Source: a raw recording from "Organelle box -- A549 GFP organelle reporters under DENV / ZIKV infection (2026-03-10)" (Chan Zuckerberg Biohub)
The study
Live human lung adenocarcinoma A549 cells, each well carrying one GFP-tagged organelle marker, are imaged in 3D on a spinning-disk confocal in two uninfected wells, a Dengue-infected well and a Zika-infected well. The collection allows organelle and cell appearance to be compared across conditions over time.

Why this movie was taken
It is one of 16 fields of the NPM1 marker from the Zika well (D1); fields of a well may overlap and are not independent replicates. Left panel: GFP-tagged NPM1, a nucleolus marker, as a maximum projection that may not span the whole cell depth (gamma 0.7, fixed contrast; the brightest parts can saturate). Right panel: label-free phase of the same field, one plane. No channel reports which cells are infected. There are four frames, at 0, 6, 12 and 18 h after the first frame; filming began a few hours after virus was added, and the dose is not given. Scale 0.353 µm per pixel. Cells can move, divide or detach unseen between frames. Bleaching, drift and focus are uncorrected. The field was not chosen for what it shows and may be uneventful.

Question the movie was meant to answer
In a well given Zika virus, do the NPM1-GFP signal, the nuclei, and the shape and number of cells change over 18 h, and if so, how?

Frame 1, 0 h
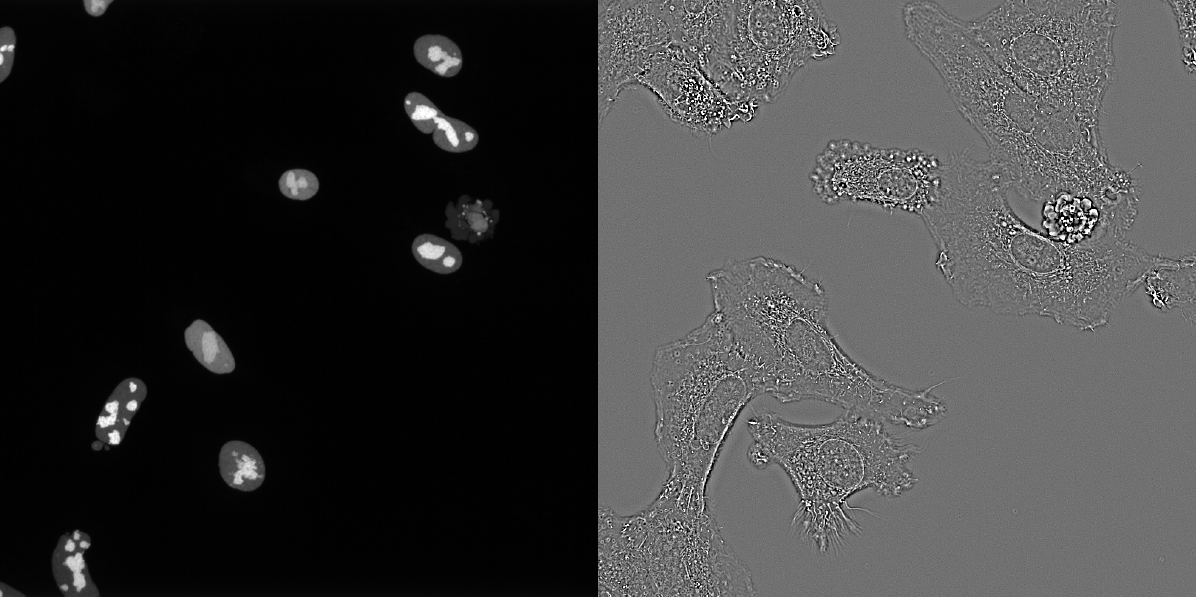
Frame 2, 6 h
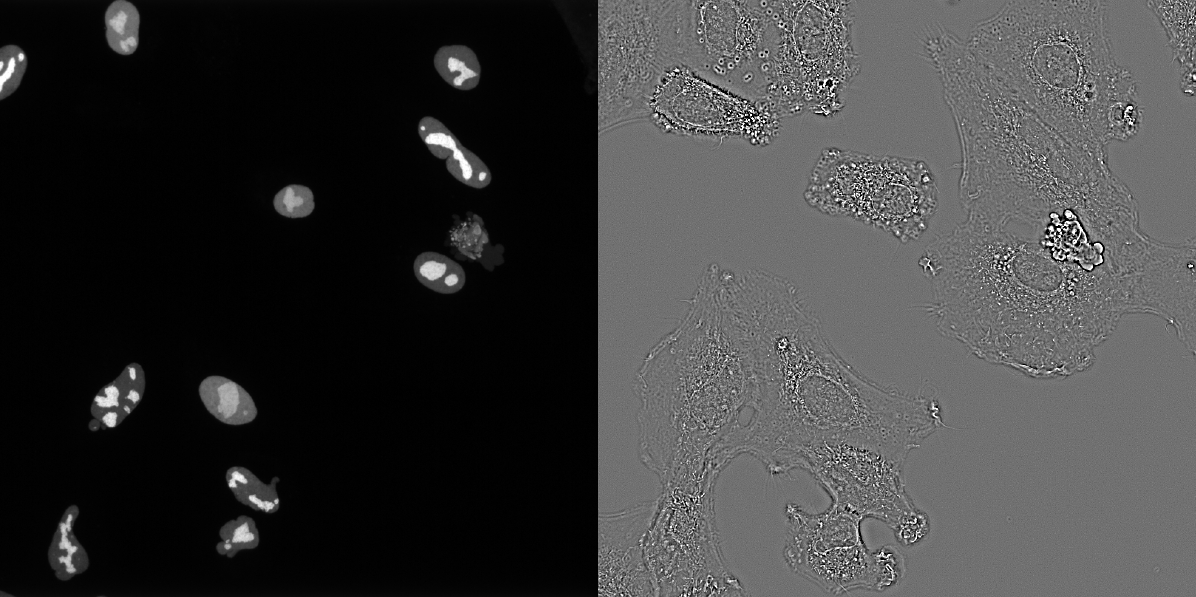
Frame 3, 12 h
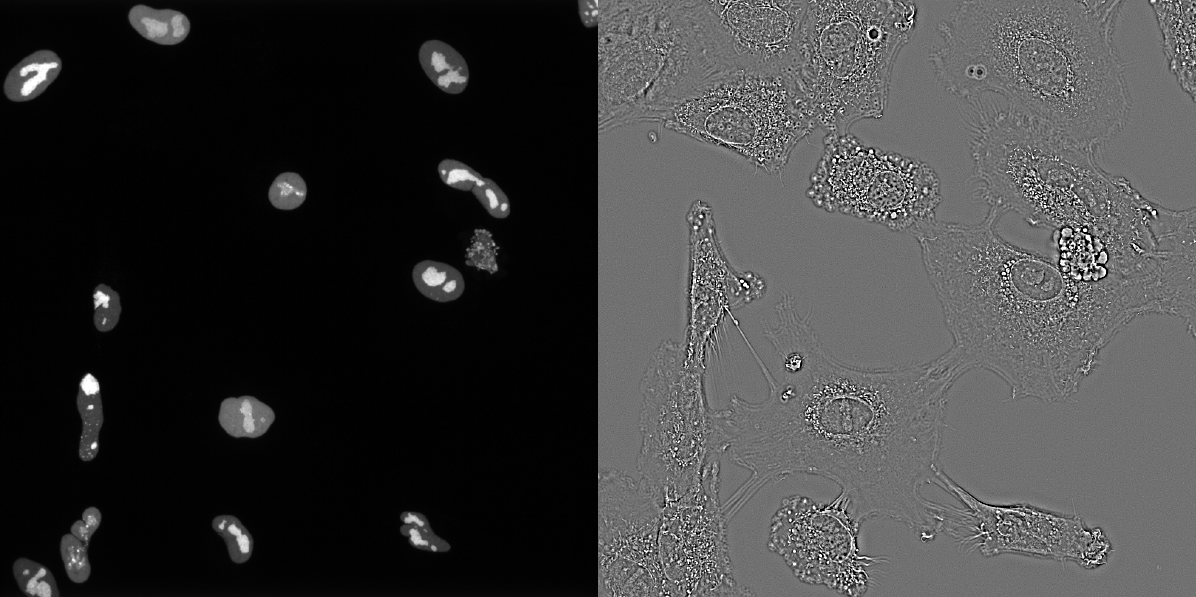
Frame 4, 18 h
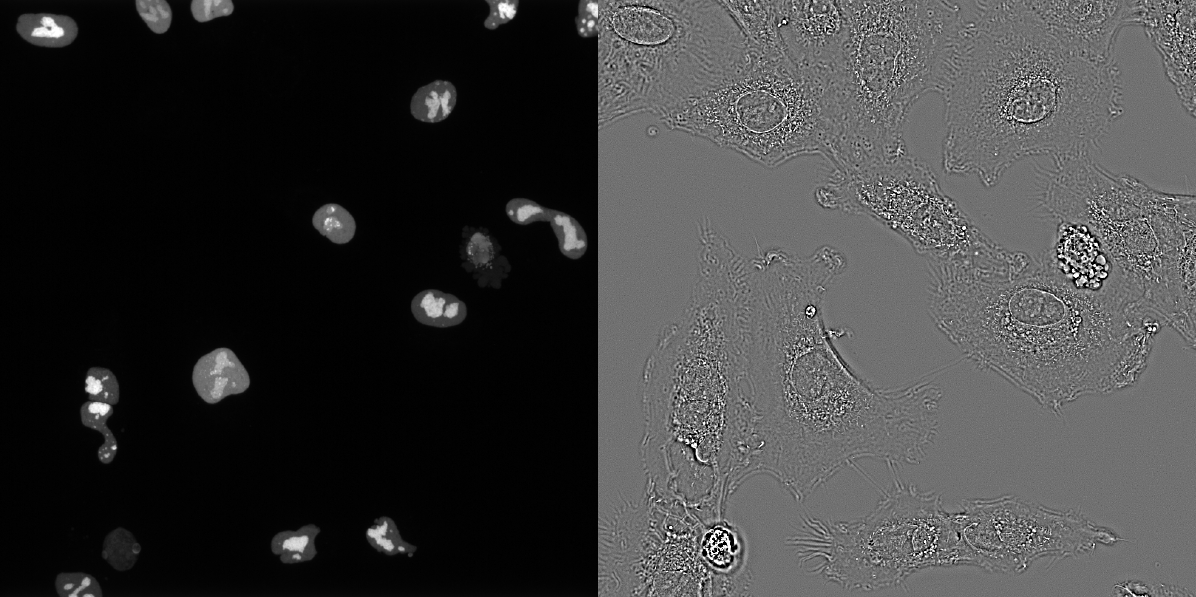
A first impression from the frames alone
A nucleolus threads through a nuclear neck for at least 6 h before it splits. The frames show NPM1 running through the neck between two lobes at 0 and 6 h, split by 12 h with one part still pointing into the neck, and only a thin bridge between widely separated lobes at 18 h. A free liquid thread would normally be expected to pinch into drops quickly. Persistence over hours suggests that chromatin, such as rDNA arrays on both sides, tethers it or that the surrounding nucleoplasm holds its shape. The cell may be slowly pulling a single nucleus apart, or sisters that never separated may remain linked, perhaps by unresolved rDNA. The late resolution of rDNA known from other systems makes the second option attractive, but it is a guess.

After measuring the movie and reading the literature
Nucleolus spans a nuclear waist, later found split
In one two-lobed cell nucleus, the nucleolus bridges the waist in two images six hours apart and is in two pieces by twelve hours while the lobes stay joined; joined nucleoli also occur in two nuclei of an uninfected well, so the shape is not a Zika effect, and what held or split the bridge was not tested.

First, what came out against the claim or could not be tested. Only four frames exist, so a bridge lasting six hours was sighted twice, not followed. No stack, DNA or lamin marker is available, so rDNA, tethers and forces are untested. And the nucleus did not measurably stretch when the nucleolus split: between 6 and 12 h the lobe centroids went from 15.2 to 14.5 um apart, the longest diameter from 32.4 to 29.9 um and the satellite nucleoli from 27.1 to 24.5 um. An earlier measure of mine suggested stretching; I no longer rely on it.

What is seen concerns one nucleus. The nucleolus, a dense liquid-like body, joins both lobes in 2 of 4 frames (0 and 6 h), at 3.4 and 4.5 times nucleoplasm level, and is separate in the other two. Its waist is 1.0-1.7 um at 0 h and 1.3-1.9 um at 6 h, so it did not thin first. At 18 h a bridge of nucleoplasm about 4 um wide, without nucleolus, still joins the lobes, which argues for one nucleus.

Could the projection have made it? At 0 or 6 h, yes in part: two nucleoli at different depths could overlap, and the 0 h notch fits two bodies that had just touched. It is less likely to have made the 12 h gap, where nucleoplasm has its normal grey, but a partial depth range and a changed pose (area fell 20%) remain possible. Saturation does not affect the gap.

Does it repeat? A nucleolus joined across a waist appears in 2 nuclei of one uninfected field, so it is not specific to the Zika well. Joined in two successive frames, or joined then split: 0 of 5 other movies. The control nucleus followed over 6 h went from a weak to a strong link.

The best reading is ordinary remodelling of an irregular nucleolus in a lobed nucleus (about 65%). About half of the largest nucleoli in unlobed uninfected nuclei are irregular, and chromatin anchoring is known to keep them so. Capillary slowness alone does not explain persistence: published values make 6 h roughly 25-45 relaxation times. So the first reader's general idea, that surroundings hold the shape, is reasonable but untested; unseparated sisters have no support.

The nearest known work shows NPM1 nucleoli elongating and splitting in nuclei squeezed through channels. What is left as new is one pair of sightings in an unconfined nucleus. The record has no paper. A stack of the 0 and 6 h images would be the first test.

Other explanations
These overlap in part with the best explanation and do not sum to 100%.
1) Two nucleoli touching or fusing at 0 h, joined at 6 h, parted by 12 h. For: notch at 0 h, thicker waist at 6 h; a control nucleus went from weak to joined. Against: change about one pixel. About 35%, a version of the main reading in which the bridge did not persist as one body.
2) Two nucleoli of one nucleus overlapping only in projection at 0 or 6 h. For: maximum projection, no z-stack. Against: joined in 2 frames, at 3-5 times nucleoplasm level. About 15%.
3) Two separate overlapping nuclei (the reader's refuter). Against: bridge of normal nucleoplasm grey at 18 h, one outline in 4 of 4 frames. About 5%.
4) Sister nuclei held by unresolved rDNA. For: two lobes. Against: the bridge is microns wide and NPM1 has left it at 18 h; no DNA marker; origin not filmed. About 5%.
5) A special chromatin or rDNA tether in the neck. General chromatin anchoring is known; a neck-specific tether is untested. About 15%.
6) Nuclear stretching pulled the nucleolus apart. Three of four distance measures go against it at 12 h. About 15%.
7) Zika effect. Against: 2 joined nuclei in an uninfected well, infection of this cell unknown. About 3%.

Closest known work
PMC11574006 (opened, passages read), nearest: NPM1-mCherry nucleoli in MDA-MB-231 protrude into constrictions, elongate and in some cases split as the nucleus squeezes through 2 um channels. Same: NPM1 nucleolus at a nuclear waist, splitting. Differs: imposed channel, 150-minute intervals; here a waist with no imposed channel, over 6-18 h, and no demonstrated squeezing.
PMC6879204 (opened, passages read): human nucleoli as low-tension liquid in viscous nucleoplasm; fusion takes hours to round up, the neck is discernable for minutes. Same: slow shape change. Differs: HeLa fusion, no nuclear waist.
PMC13144362 (opened, passages read): Ki-67 and chromatin anchoring keep nucleoli irregular. Differs: no waist or splitting.
PMC8613291 (opened, passages read): simulated chromatin network hinders merging and makes two nucleolar droplets metastable. Differs: simulation, no nuclear waist.
PMC9377710 (not opened, abstract): bilobed nuclei with nuclear F-actin in Xenopus extract.
Left as new: only the pair of sightings 6 h apart across a waist in an unconfined nucleus, n = 1.

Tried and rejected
Stretching as the cause of the split: suggested by lobe-peak distance, not borne out by centroid distance, longest diameter or satellite spacing. Thinning before the split: not seen, waist equal or thicker at 6 h. My first argument that capillary slowness alone explains persistence: withdrawn, since 6 h is roughly 25-45 capillary times. Census 'crossing' as a test of joining: too loose; it flagged main frame 3, which is separate, and 2 of 4 control nucleus-frames that failed the join test. Its necked counts include touching neighbours, so they are not rates. Shortest-chord neck width: invalid at 12 and 18 h (0.0 and 1.1 um, chords grazing the edge), not used. Two separate nuclei: disfavoured by the 18 h bridge. Zika specificity: not supported. Lobe-to-lobe NPM1 shift at 18 h: not pursued, pose can produce it. Literature on interphase nucleolar or rDNA bridges in human cells: none found.

